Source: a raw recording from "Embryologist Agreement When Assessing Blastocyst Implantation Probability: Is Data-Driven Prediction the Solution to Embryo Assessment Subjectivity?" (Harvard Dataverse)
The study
Each recording follows one human IVF embryo in a time-lapse incubator. The deposit's spreadsheets show that embryologists and a model graded the videos for implantation probability, and that three embryologists gave morphology scores. There are no treatment or control groups. This embryo's grades and outcome are not given.

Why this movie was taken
It is one recording of many, collected as material for grading and not chosen for any particular event. It shows one living embryo in a round microwell (EmbryoScope-type incubator, inferred). Grey is label-free transmitted light at one focal plane; there is no fluorescent marker. The large ring is the well wall. 467 frames, about 15 min apart, run from 0.8 to 117.6 h on the instrument's clock (zero not stated; inferred: insemination). Frame 100 = 25.6 h, 200 = 50.6 h, 300 = 75.8 h, 400 = 100.9 h. Pixel size, insemination method and culture conditions are unknown; no stimulus is recorded. The movie comes from a compressed MP4, shrunk, with corner labels blanked and no registration. Abrupt whole-field changes of position, focus or brightness are probably from the instrument or dish handling. Material outside the focal plane may be missed.

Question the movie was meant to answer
How does this embryo's appearance change over the recording, and when, as a basis for judging its implantation probability?

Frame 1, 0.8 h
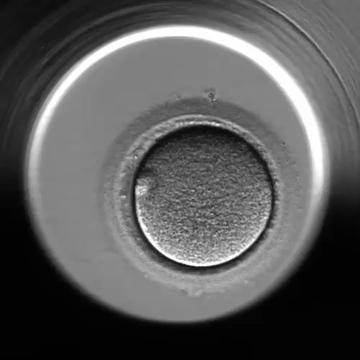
A human egg sits here as a single cell inside its zona pellucida, the glycoprotein coat that binds sperm and later holds the blastomeres together. In human embryos generally, sperm entry triggers calcium oscillations that make the egg finish meiosis II and expel a second polar body. Two pronuclei then form, meet and break down about a day after insemination. Early cleavages divide the large cytoplasm without growth and run on maternal mRNA and protein, until the embryonic genome takes over around the four- to eight-cell stage. Compaction and a fluid-filled blastocyst should follow by day five. The recording tests whether this embryo keeps that schedule, and how evenly it divides, as clues to implantation potential.

At 0.8 h the cell is undivided, round and evenly granular, and it nearly fills the zona, leaving little perivitelline space. No pronucleus is visible, which fits an egg at or just after insemination, when the maternal chromosomes would still be completing meiosis. Fertilization itself cannot be confirmed yet. A small bright patch at one edge of the cell may be a polar body overlying the cortex or a local cortical specialization; one focal plane cannot decide. Small clumps outside the zona are probably residual cumulus material.

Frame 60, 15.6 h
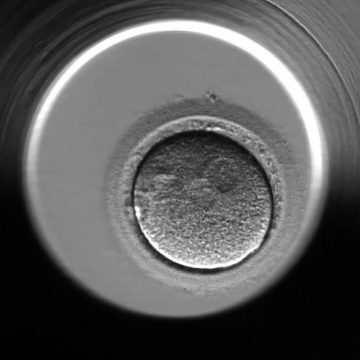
The egg has become a zygote: it has probably completed meiosis II and is rebuilding the two parental genomes into pronuclei. A small body appears just outside the cell between 3.1 and 3.6 h, beside the bright cortical patch. It is probably the second polar body, which in other human zygotes comes out about 3.6 to 4 h into time-lapse culture (PMC11989818), though a first polar body turning into focus would look similar.

The cytoplasm stays uniform until about 8 h. A smooth, rounded zone is faintly visible by 9.6 h, and by 12.1 h two such zones lie side by side off-centre. These are probably pronuclei, which exclude the granular organelles. They remain close together at 15.6 h, the outer one clearer and apparently larger. In human zygotes generally, microtubules from the sperm centrosome and dynein draw pronuclei together while DNA replicates.

The bright patch becomes more diffuse and extends inward, favouring a cytoplasmic feature over an overlying polar body. A third pronucleus there cannot be excluded in one plane. Neither pronuclear breakdown nor cleavage has occurred.

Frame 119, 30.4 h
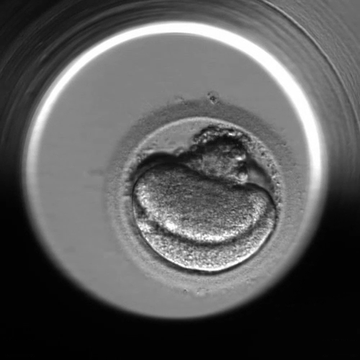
The zygote has finished the pronuclear stage and cleaved, and one of its two daughter cells is now fragmenting heavily. By 20.6 h two pronuclei abut, with small dense spots, probably nucleolar precursor bodies, inside them; in one, a bright spot lies at the interface, and by about 22 to 26 h several spots gather there. In human zygotes generally, nucleoli and chromatin gather there before the parental chromosomes meet on the spindle. No third pronucleus appears in this plane, and the cortical patch spreads as streaks, which weakens that possibility.

The pronuclei are still outlined at 26.4 h and gone by 26.9 h, so their envelopes broke down as the cell entered mitosis. The cortex flattens unevenly until 27.6 h, then the cell rounds up tautly. It cleaves between 28.6 and 28.9 h, about 2 h after breakdown, slightly late if time zero is insemination. The lens between the two blastomeres is where they overlap. From 29.1 h the free surface of one blastomere ruffles, shrinks and sheds a jagged cluster, while its sister stays smooth. Unstable cortical actomyosin probably drives this; fragments remove cytoplasm and sometimes chromosomes, an unfavourable sign.

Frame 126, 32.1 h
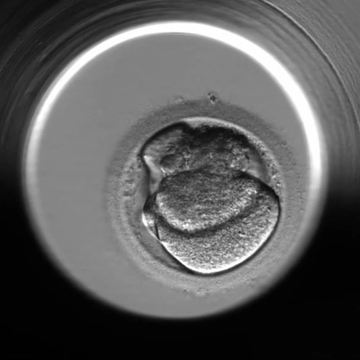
The cortex of one daughter cell stays highly active for hours after the cleavage furrow formed, while its sister keeps a smooth outline at first. A smooth bleb rises from the shoulder of the ruffling blastomere by 30.6 h and reaches the zona by 30.9 h. Its clear interior suggests that pressure pushed fluid cytoplasm through weakly supported cortex faster than organelles could follow. It does not visibly retract. By 31.6 h it has broadened against the fragment cluster and looks more granular, while the lens where the two cells overlap narrows. Cytoplasm is probably flowing back into this side of the ruffling cell, though rotation could contribute.

From 31.1 h the flank of the smooth blastomere below the bleb indents and pulls away from the zona, opening perivitelline space beside a small bright body, perhaps a polar body or fragment. Uneven actomyosin contraction would explain both changes. By 32.1 h the embryo still consists of two large blastomeres, one smooth and one with a rough, irregular surface; no third cell is evident. Abscission between them cannot be judged here. This disorderly division weakens the prognosis.

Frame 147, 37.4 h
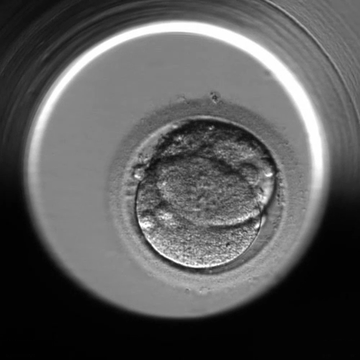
The embryo is settling out of its violent first division into a calmer, probably interphase state. The angular bleb rounds into the rough blastomere by 32.9 h, and its outline is largely lost by 33.9 h. That blastomere then fills out, so that by 37.4 h its free edge follows the zona as a smooth curve with debris over one shoulder. Much of its ruffled surface was probably drawn back into the cell rather than shed.

The other blastomere also remodels its cortex. It puts out a thin-walled bleb at 32.4 h, and its indented flank is deepest at 32.9 h, beside small rounded bodies in the perivitelline space, then smooths by 33.9 h. From 34.9 h a lobe fills that space, and by 37.4 h the cell is evenly rounded while a gap has opened on the opposite side. Relaxing actomyosin tension would explain the rounding; the shift of space suggests the blastomeres also slide or rotate within the zona. Bright granular patches in the lobe could be cytoplasmic or overlying fragments.

Two overlapping blastomeres persist, with no new cleavage and no clear nuclei in this plane. Some fragments remain, so part of the cytoplasm has been lost.

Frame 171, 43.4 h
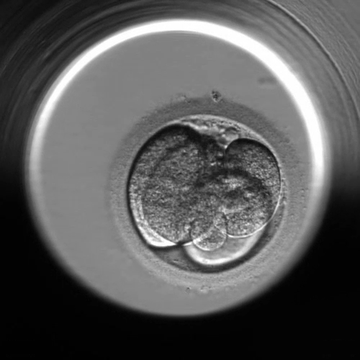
The embryo has entered its second round of cleavage after a quiet interphase. Until 40.4 h its two large blastomeres only round up and shift slightly, and no nuclei are clear. The lens between them is their zone of overlap rather than another cell. At 40.7 to 40.9 h a deep notch sets them apart, probably as they stiffen for mitosis; by 41.4 h they have rearranged, and by 41.9 h deep clefts separate several lobes. At 43.4 h there are probably four blastomeres: two profiles on one side, and others overlapping on the opposite side and underneath. One plane cannot give an exact count or show which parent divided first.

The roughly 12 to 13 h since first cleavage fits a normal second human cell cycle, with spindle-positioned actomyosin rings cutting the cytoplasm, and fits a first division into two cells rather than three. A small rounded body, first distinct at the cleft as these divisions finish, may be a fragment or polar body. Debris now appears confined mainly to one cleft; some fragments may have been reabsorbed or hidden. Uneven cell sizes remain a concern.

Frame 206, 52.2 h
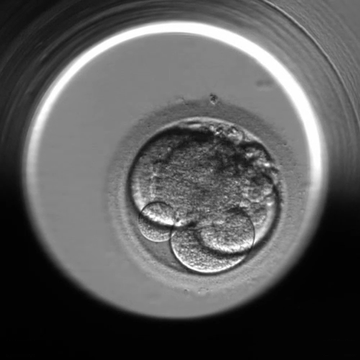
The embryo is in a post-cleavage interphase: no new furrow appears in this plane, and about four blastomeres remain plausible, with some hidden by overlap. A pause of this length fits the human third cell cycle, when embryonic genome activation is generally beginning, though these images cannot show that.

The blastomeres are slowly rearranging instead. One sharply outlined blastomere slides along the zona, the small round body travels the same way, and fragments spread from the cleft onto the flank it vacates. The large overlapping cells shift much less and the clump outside the zona stays put, so the cells slip past one another rather than the whole embryo turning. Weak cadherin adhesion before compaction, with cortical relaxation, probably permits this.

The small body persists at roughly a quarter of the zona's inner diameter, too large for a typical polar body, correcting my earlier suggestion. It is probably a big fragment or tiny blastomere. Debris is also more extensive than I judged at 43.4 h, so fragmentation and uneven cell size remain unfavourable.

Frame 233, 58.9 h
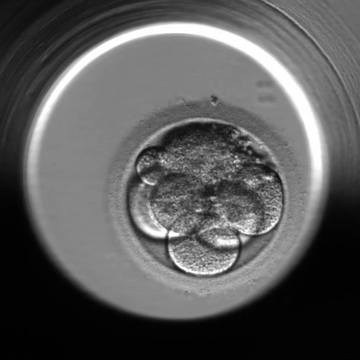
The embryo is in its third round of cleavage, and its blastomeres are dividing out of step. At 53.4 h the broad cell mass is suddenly cut by a deep cleft on one flank and another above the outermost blastomere, about 11.5 h after the second round, so cell-cycle timing remains plausible. The opposite flank stays broad until 55.9 h, then at 56.2 h a separate rounded lobe stands there. More overlapping profiles fill the centre by 58.9 h. Roughly six to eight blastomeres are likely, but sliding and overlap prevent an exact count or lineage. The outermost blastomere elongates around 55.4 h, then rounds again; whether it divided is unresolved.

The small round body moves along the zona without visibly dividing or growing, which favours a large fragment over a blastomere. Dividing neighbours probably push it along. Fragments persist between the clefts and zona. Cell outlines remain sharp, so compaction has not begun. Continued division is encouraging, although the asynchrony and fragmentation still weigh against implantation.

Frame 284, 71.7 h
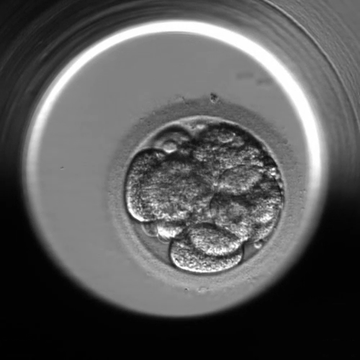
The embryo is still cleaving, but one flank has become very fragmented or finely divided. The outermost blastomere is large and round at 58.9 h. By 61.0 h only a narrow lobe remains there, beside a small body and a new overlapping profile, and by 63.2 h two nested outlines lie there. It probably divided, shedding some cytoplasm, although sliding could contribute.

Between 63.7 and 64.4 h, the smooth blastomere on the adjacent flank begins to give way to a scalloped row of small bodies. Unstable cortex during division would explain this; cell breakdown is an alternative. Larger oval profiles are clearer there by 71.7 h, so some intact cells probably survive. On the opposite flank the largest remaining blastomere changes between 69.2 and 69.5 h into a smaller lobe with new profiles beside it, so it probably divided too.

The small round body turns pale, then contains a vesicle by 69.5 h, suggesting a degenerating fragment. About eight or more blastomeres are plausible near day three, but fragments make counting unreliable. Central outlines blur from 65.5 h, partly because focus softens near 66.6 h, then resharpen, so sustained compaction has not begun. The renewed fragmentation worsens the prognosis.

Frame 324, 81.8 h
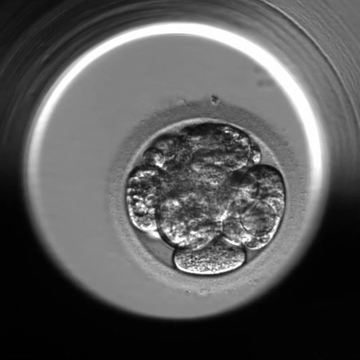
The embryo completes another wave of cleavage, then makes an early, incomplete attempt at compaction. The large smooth blastomere on one flank is intact at 73.5 h but replaced by several smaller lobes at 75.0 h, so it probably divided, and many overlapping profiles now crowd the centre. On the opposite, previously scalloped flank a clear bulge swells out at 73.0 h and merges by 73.7 h into a large, smooth lobe. This was probably a fluid bleb, and the lobe shows that much of that flank is living cell rather than debris. More than eight cells are likely, though no exact count is possible.

From 78.5 h central boundaries blur, and at 80.0 h the core looks almost continuous. E-cadherin adhesion and cortical tension, which flatten human blastomeres together around day four, would explain this; overlap or defocus could contribute. Between 80.8 and 81.3 h clefts deepen again between rounded lobes, and the outermost cell stands apart with a broad, flattened contact, so adhesion is not yet stable; renewed division could also loosen it.

One flank lobe fills with small vesicle-like bodies, suggesting vacuolation or fragmentation. A rounded profile in the opposite lobe could be a vacuole or an overlapping cell. Reaching this stage is encouraging, but cells and fragments may be left out of the morula.

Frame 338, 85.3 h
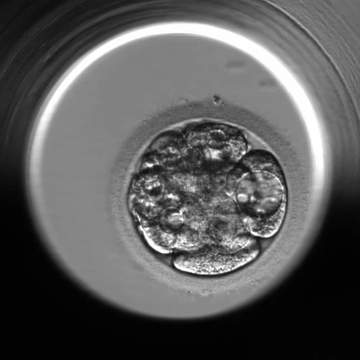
The embryo resumes compaction, but one cell is accumulating fluid in a large vacuole. In the vacuolated lobe, the rounded profile seen at 81.8 h becomes sharply bounded and clearer, widening about 1.4-fold by 85.3 h. This favours a vacuole over the overlapping cell I allowed earlier, and if it is roughly spherical its volume has more than doubled. Ion-driven water entry or fusion of smaller vacuoles could explain this, although a focus shift may exaggerate it. Patches inside could be overlying or enclosed material. A smaller vacuole-like body clears in the opposite lobe from about 83 h. These separate compartments within lobes do not look like a shared blastocoel.

Meanwhile, the cleft on the vesicle-filled flank closes by about 84 h, and the outermost cell spreads along its neighbours, probably through stronger cadherin adhesion and cortical tension. It and the vacuolated lobe stay sharply outlined, so compaction remains partial. In other human embryos, large vacuoles are associated with poorer blastocyst formation.

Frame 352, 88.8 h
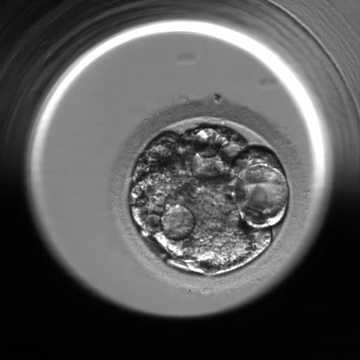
The embryo is compacting more fully, and the outermost cell is joining the morula, which weakens my earlier concern that it would be left out. Its sharp inner boundary at 85.3 h becomes broken by about 87 h, and by 88.8 h its cytoplasm looks continuous with a smoother core. E-cadherin contacts spreading under cortical tension would explain this; the membranes probably persist but are no longer resolved, since fusion is not needed to hide them.

Vacuolation advances in parallel. The smaller vacuole in the opposite lobe widens about 1.4-fold, steadily from 85.8 h, so real filling is more likely than a focus change. The large vacuole widens little but comes to occupy most of its lobe, leaving a thinner rim of cytoplasm on one side, and that lobe stays outside the compacted mass. A third pale compartment, possibly another vacuole, appears in the lobe beside it. These cavities remain separate, so I see no clear blastocoel. The vesicle-filled flank also stays irregular, so prognosis improves only partly.

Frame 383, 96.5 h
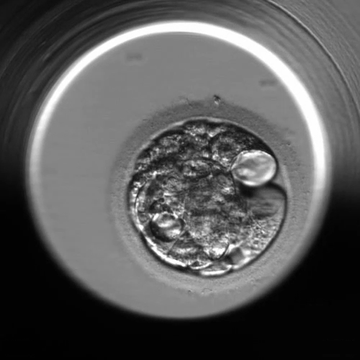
The embryo is reorganising around a more compact core, while the vacuolated lobe changes abruptly from an isolated bulge into a cell spreading beneath the zona. The outermost cell first regains a cleft with its neighbours by about 91 to 92.5 h, so I overstated how securely it had joined the morula at 88.8 h.

The large vacuole stays broad until 95.3 h, though its contents clear, and a small vesicle appears in the neighbouring perivitelline gap by 93.3 h. Between 95.0 and 95.3 h the lobe's granular cytoplasm spreads into that gap, probably through relaxing cortex and growing adhesion. By 95.5 h the single broad vacuole has been replaced by a bright pocket and, beside it, a smooth grey pocket continuous with the outermost cell; the bright one is rounder and smaller at 96.5 h. So fast a change suggests the vacuole discharged or split, although rotation could mimic this. The other vacuole widens until 91.3 h, then shrinks.

A curved boundary now separates core from outer cells, perhaps an early inside-outside arrangement. The grey pocket could be a nascent blastocoel, but it is small and unproven. This flexibility is encouraging, but vacuolation remains unfavourable.

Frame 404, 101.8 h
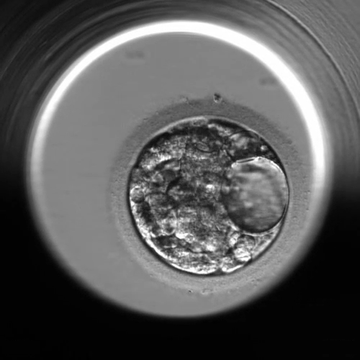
The embryo now holds one large fluid compartment beneath the zona, probably formed when the bright vacuole and adjacent grey pocket joined. By 97.5 h the two overlap within a broad clear outline, and by 98.3 h it looks like one oval. The discharge I proposed at 96.5 h therefore now seems less likely than regrouping or rotation of fluid spaces. Internal arcs until 101.1 h suggest a remaining partition or overlapping wall.

The compartment then rounds and shifts toward the outermost cell. It widens by about 10% between 98.3 and 100.1 h but not clearly afterwards, so steady pumping is not evident. Blastocoel formation fits the timing, with Na⁺/K⁺-ATPase drawing water behind tight junctions, but a giant vacuole is equally possible: no trophectoderm lining is resolved and the zona is not stretched.

The opposite vacuole dims after 98 h, but a round profile is still there at 100 to 101 h, so it has probably turned or left focus rather than emptied. The outermost cell gains clefts from 99.1 h, then shows smaller bodies, suggesting division, fragmentation or crowding. Prognosis remains guarded.

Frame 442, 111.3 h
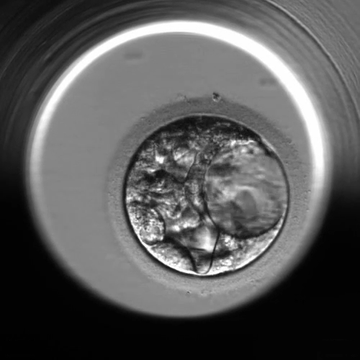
The embryo now fills with fluid in two places, and only one of them holds it. From 103 to 105.8 h the embryo widens by about 5%, pressing on its zona, as clear, angular spaces crossed by thin membranes open among the cells away from the large compartment. Fluid pumped behind epithelial seals, parting cells that stay attached, would look like this, so these spaces are the better candidate for an early blastocoel. Between 105.8 and 106.8 h the embryo falls back to its earlier width, the angular spaces largely close and a gap opens under the zona, probably because a junction leaked.

The large compartment does not share that loss. It widens through the whole interval to about 1.3 times its diameter by 111.3 h, roughly doubling in volume if near-spherical. It is therefore probably sealed off from the angular spaces, as a giant vacuole or a separate lumen would be. Its outer wall flattens briefly at 110.1 to 110.3 h, with another gap under the zona, then rounds again. From 110.6 h angular spaces reopen beside it and reach the zona, and the embryo re-expands.

No continuous trophectoderm or distinct inner cell mass is resolved, and a rounded granular cell or fragment stays apart at the zona. Prognosis improves modestly.

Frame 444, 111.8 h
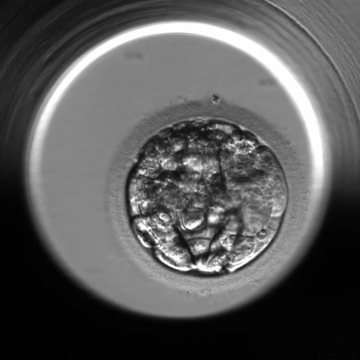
The embryo abruptly loses its large fluid compartment, probably because the wall or a cell-cell seal ruptured. At 111.3 h the compartment is round and taut. By 111.6 h its sharp boundary is gone, the partition beside it has moved toward the emptied side, and granular cytoplasm covers most of the area, leaving only a small clear patch. Loss within about 15 min, after hours of filling, fits a pressure-driven leak rather than reversed ion pumping. The well wall stays equally sharp, so a focus change is unlikely; rotation could contribute.

By 111.8 h the embryo's smooth edge has become scalloped, with small gaps under the zona, so rounded cells are probably recoiling as tension falls. The embryo narrows by about 2% at 111.6 h and 3% at 111.8 h, roughly a tenth of its volume if it shrinks evenly, so much of the fluid probably left the embryo and the rest may have passed into other spaces. The angular cleft narrows but persists.

Human blastocysts can collapse this way and refill, but a bursting giant vacuole would look similar. The modest gain I credited at 111.3 h is therefore insecure.

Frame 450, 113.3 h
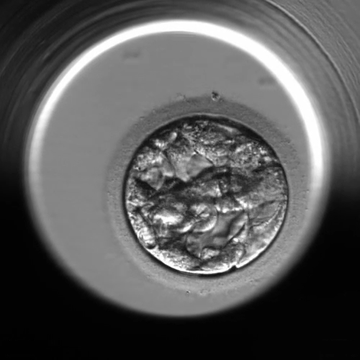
The embryo recovers from its collapse within about an hour, refilling as several angular spaces rather than one large chamber. Recoil first continues: by 112.3 h a deep notch opens under the zona on the emptied flank, between rounded lobes, as expected when cortical tension rounds cells no longer stretched by fluid. From 112.6 h those lobes flatten again, and by 113.3 h the embryo has regained almost its full width and fills the zona with a nearly smooth outline.

Meanwhile, the original angular cleft broadens, and a second clear, angular space appears on the opposite side of the embryo and enlarges. Thin membranes stretched between corners suggest fluid parting cells that remain attached, since a lone vacuole usually rounds up. Resealed junctions and continued ion pumping probably drive this; the gain in width means more than redistributed fluid, though spreading cells could help smooth the outline. These spaces support early blastocoel formation. They do not settle what the lost round compartment was, because it has not re-formed, so a burst giant vacuole remains possible. The zona remains thick and no inner cell mass is resolved.

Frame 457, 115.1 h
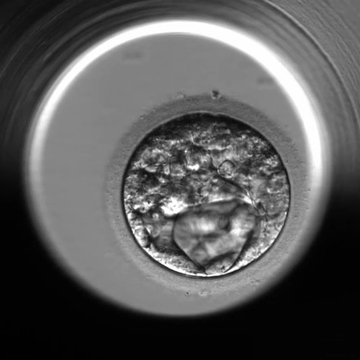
The embryo goes through another quick leak and refill, and its visible fluid ends up mostly in one cavity. Both angular spaces widen until 114.1 h, when thin membranes still cross the one deeper among the cells and the embryo is wider than before its earlier collapse. By 114.3 h, within about 15 min, the embryo has narrowed by about 3%, a notch has opened under the zona and the deep space has gone, with granular cytoplasm and a rounded cell or vesicle in its place. The recoil points to outward leakage through a failed junction. Focus softens slightly at the same moment and may help hide the deep space.

The opposite space is not lost. It keeps widening from a slit into a broad chamber by 115.1 h, while the embryo regains most of its width, so ion pumping behind resealed contacts probably continues there. In models of early embryos, pressure differences also drive fluid from small lumens into a dominant one (PMC8445475); some of the lost fluid may have moved that way.

Granular cells flatten between chamber and zona, perhaps as early trophectoderm. A ring-like profile at 114.8 h is probably an overlying cell or vesicle. No distinct inner cell mass is resolved, so improvement remains modest.

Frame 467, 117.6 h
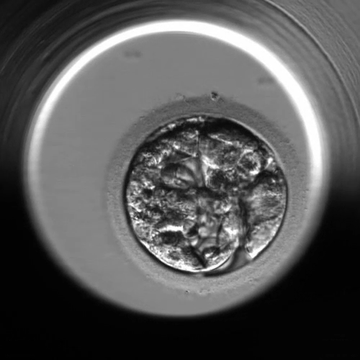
The embryo goes through another leak, refill and collapse cycle, so its fluid is not yet held behind a stable epithelium. By 115.6 h the embryo has narrowed by about 3% and the chamber is smaller, while a clear space reopens deeper among the cells, so fluid has not settled in one cavity.

From 116.1 to 116.8 h the deep space widens quickly, the other chamber stays broad, and the embryo stretches the zona to the greatest width of the recording, about 6% more in an hour, so total volume probably rises through ion pumping, not just redistribution. Thin membranes and a bridge of granular cytoplasm divide the spaces. A small vesicle shifts within the deep one, favouring a fluid-filled cavity.

Between 117.1 and 117.6 h both spaces shrink, the embryo narrows by about 5%, and a notch opens beneath the zona between rounded cells, probably because a junction failed under pressure. Shared loss suggests connected spaces, though focus could contribute. In blastocysts that collapse repeatedly, live birth is less frequent (PMC10546075), although these contractions are small and come before a mature blastocyst.

The recording ends with unstable early cavitation, a thick zona and no resolved inner cell mass; with earlier fragmentation and vacuolation, implantation prospects look guarded.

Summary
A human embryo divides a fixed cytoplasm into smaller cells, joins them by cadherin adhesion, then normally pumps fluid behind a sealed epithelium. This egg was undivided at 0.8 h, and a probable second polar body appeared by 3.6 h. Two probable pronuclei were visible from 12.1 h and gone by 26.9 h. The first cleavage, at 28.6 to 28.9 h, gave two large cells; one then ruffled and fragmented heavily, with blebbing until about 32.5 h, before regaining a rounded outline. About four cells followed from 41.9 h, six to eight by 58.9 h, and more than eight by 75.0 h, with renewed fragmentation near 64 h.

Compaction began near 78.5 h but reversed and stayed partial, while vacuoles filled from 81.8 h. A large fluid compartment formed by 98.3 h, swelled until 111.3 h, and was lost within about 15 min. Separately, angular spaces opened between cells from about 104 h, and the embryo repeatedly expanded and recoiled by 3 to 5% in width, with losses at 106 to 106.8, 111.6, 114.3, 115.3 and 117.1 to 117.6 h. This suggests a leaky early blastocoel beside what may have been a giant vacuole. No inner cell mass or continuous trophectoderm was resolved.

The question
The movie answers partly. It shows clearly when appearance changes: first cleavage (28.9 h) with fragmentation (29.1 to 32.1 h), probably four cells (41.9 to 43.4 h), vacuolated partial compaction (81.8 to 96.5 h), a large compartment (111.3 h), and repeated loss of fluid (106 to 117.6 h). Cleavages roughly keep schedule; pronuclear loss and first cleavage are slightly late if time zero is insemination, but no later than in two other embryos of this collection. Those two had a large cavity and clustered inner cells by about 110 to 115 h, one of them after heavy early fragmentation, so fragmentation alone does not decide. Vacuolation and unstable cavitation by the end make my implantation estimate guarded to low. That is judgement, not outcome: grades and outcome are not given, one focal plane hides cells, and chromosome content and endometrial receptivity are invisible.

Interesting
First, the embryo expanded over one to three hours and recoiled within 15 to 60 min, at least five times in 12 h. Junctions that fail under pressure and reseal could explain this sawtooth. I am confident of the cycles, less of the route. Multi-plane imaging at one-minute intervals, a dextran tracer, and ZO-1 staining would test it.

Second, the large compartment kept swelling while the angular spaces emptied at 106.8 h, and it arose where a vacuole and a grey pocket met (96.5 to 98.3 h). It may have been one cell's vacuole rather than blastocoel. Confidence is moderate that the two were separate, low on what the compartment was. Membrane-labelled three-dimensional imaging would show whether one cell encloses the fluid; ouabain would test dependence on Na⁺/K⁺-ATPase.

Third, one daughter cell ruffled violently after first cleavage, yet the next division came 12 to 13 h later. Cortical tension may fail in one cell while the cell-cycle clock keeps running. I am confident of the ruffling and the timing. Live actin and chromosome imaging in donated research embryos could test this, with sequencing of cells and fragments to seek chromosome loss.

